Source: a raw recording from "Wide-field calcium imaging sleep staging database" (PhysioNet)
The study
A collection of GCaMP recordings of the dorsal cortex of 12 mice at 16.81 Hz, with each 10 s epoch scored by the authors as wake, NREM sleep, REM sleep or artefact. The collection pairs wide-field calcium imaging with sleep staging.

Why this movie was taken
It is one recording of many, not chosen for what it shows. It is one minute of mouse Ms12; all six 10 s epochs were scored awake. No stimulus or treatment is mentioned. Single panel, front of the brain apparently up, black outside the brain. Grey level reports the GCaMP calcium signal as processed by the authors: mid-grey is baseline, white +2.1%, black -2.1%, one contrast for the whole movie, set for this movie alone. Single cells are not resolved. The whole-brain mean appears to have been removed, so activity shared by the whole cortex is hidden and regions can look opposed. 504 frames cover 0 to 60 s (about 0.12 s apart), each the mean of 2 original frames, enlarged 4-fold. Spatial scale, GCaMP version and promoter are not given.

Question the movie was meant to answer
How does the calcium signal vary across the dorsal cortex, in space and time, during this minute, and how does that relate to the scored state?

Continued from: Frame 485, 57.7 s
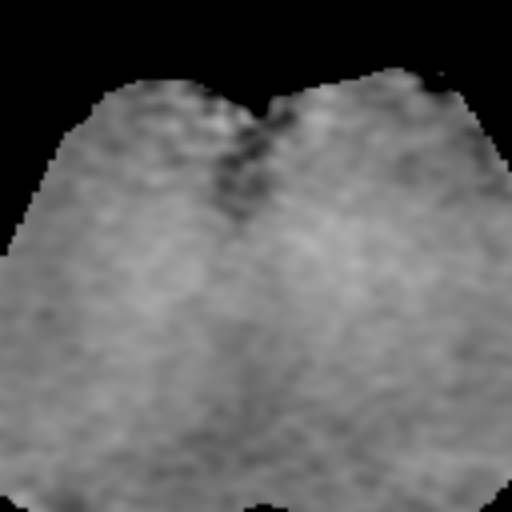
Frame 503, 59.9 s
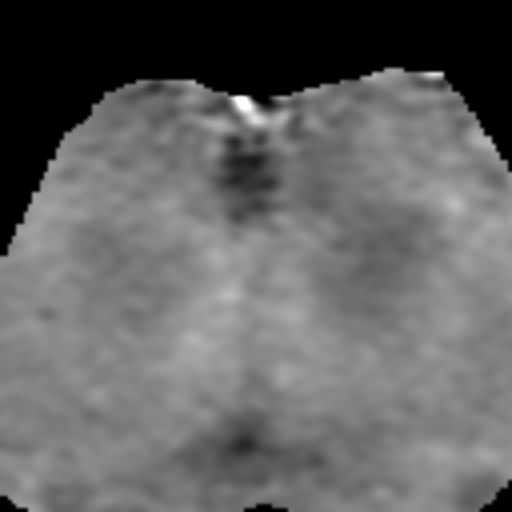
The midline ends the minute low, dipping twice more after almost reaching baseline for a moment at 58.0 s. Medial frontal cortex and the posterior midline zone fall together to their deepest at 58.7-59.1 and 59.9 s and ease together at 59.2 s. They move so closely that one cause is likely, whether shared arousal-related drive or blood and motion along the sinus. The small dark posterior focus at 59.9 s lies near the sinus confluence, which favours a venous share in that dip.

Frontolateral cortex rises briefly at 58.4 s, more in one hemisphere, as the mild central elevation fades, and is back near baseline by 58.8 s. Because the midline deepens after this rise ends, a linked release of the two looks weak again. Sensorimotor cortex of one hemisphere stays raised to about 59.2 s. By 59.9 s central cortex is low on both sides, deeper in that same hemisphere; sensorimotor firing may have fallen, or blood volume risen.

All of this falls within scored wakefulness, so one state label covers many regional patterns here; without behavioural records, their causes remain open.

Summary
The awake cortex moved among several regional patterns, as neuronal firing admits calcium that GCaMP reports. Long-range corticocortical, callosal and thalamic links probably coordinate these areas.

Three systems dominated: a midline pair (medial frontal cortex and a posterior midline zone), frontolateral cortex, and central sensorimotor cortex. Medial frontal cortex was mostly raised until about 32 s, declined through baseline near 38 s, and was mostly low from 42 s. The two midline sites moved closely together (correlation about 0.8). The posterior one lies near the venous sinus confluence, behind the patches that are probably retrosplenial in this mouse's REM sleep, so it may be largely vascular.

Sensorimotor cortex rose on both sides around 19.1, 53.0, 55.2 and 57.6 s, and was often low on both sides at 27-37 s, deepest at 32.8 s. Frontolateral cortex rose in both hemispheres near 33.0, 37.7, 43.2 and 57.1 s, the last two ending within half a second.

Between 24.1 and 27.0 s, abrupt midline and posterior changes followed the presumed sinuses; shorter ones came at 15.0-15.4, 19.3, 22.3, 35.2 and 55.1 s. Blood or brain motion probably outweighed firing there. Movement and arousal are plausible drives throughout, but neither was recorded.

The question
Partly answered. The signal clearly varies by region: often mirrored across the midline, sometimes one-sided (48.9 s), and changing over fractions of a second to several seconds. Compare weak frontolateral elevation at 0.0 s, paired sensorimotor patches at 19.1 s, the near-uniform pattern at 51.3 s and the midline low at 59.9 s. The mirrored frontolateral and sensorimotor patches are the most convincing neuronal signals; the midline is the least.

All six epochs were scored awake, so one label covers many patterns, and the label cannot explain their changes. With no sleep in this minute, it cannot show what distinguishes wakefulness. Removing the mean hides global changes and can create opposition between regions, and vascular-looking signals limit neuronal interpretation.

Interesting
1. Medial frontal cortex shifted from about 0.5% above to 0.5% below baseline between roughly 32 and 44 s. This could reflect a slow change in arousal within wakefulness, or slow blood-volume change beneath the sinus. Confidence is low from one minute. Longer recordings with pupil and EEG measures, a calcium-insensitive fluorophore and frontal and retrosplenial electrodes would test it.

2. Sinus-shaped disturbances recurred. The largest, at 24.1-27.0 s, came with paired sensorimotor patches that brightened as the midline fell and faded as it surged, followed by a central midline low with vein-like lines (26.0 s) and paired central lows (28.4 s). One movement could have shifted the brain, raised venous pressure and recruited cortex. I am fairly confident of the vascular or motion component, less so of the movement, and the patches may be partly a by-product of correction. Body video, abdominal EMG and reflectance imaging would test it.

3. Frontolateral cortex shut off on both sides at 43.3-43.5 and 57.1-57.4 s, perhaps as shared orofacial drive ended. The timing is clear, the cause a guess; the final step at 43.5 s is too fast for GCaMP alone. Face video with unilateral thalamic or callosal silencing would test it.

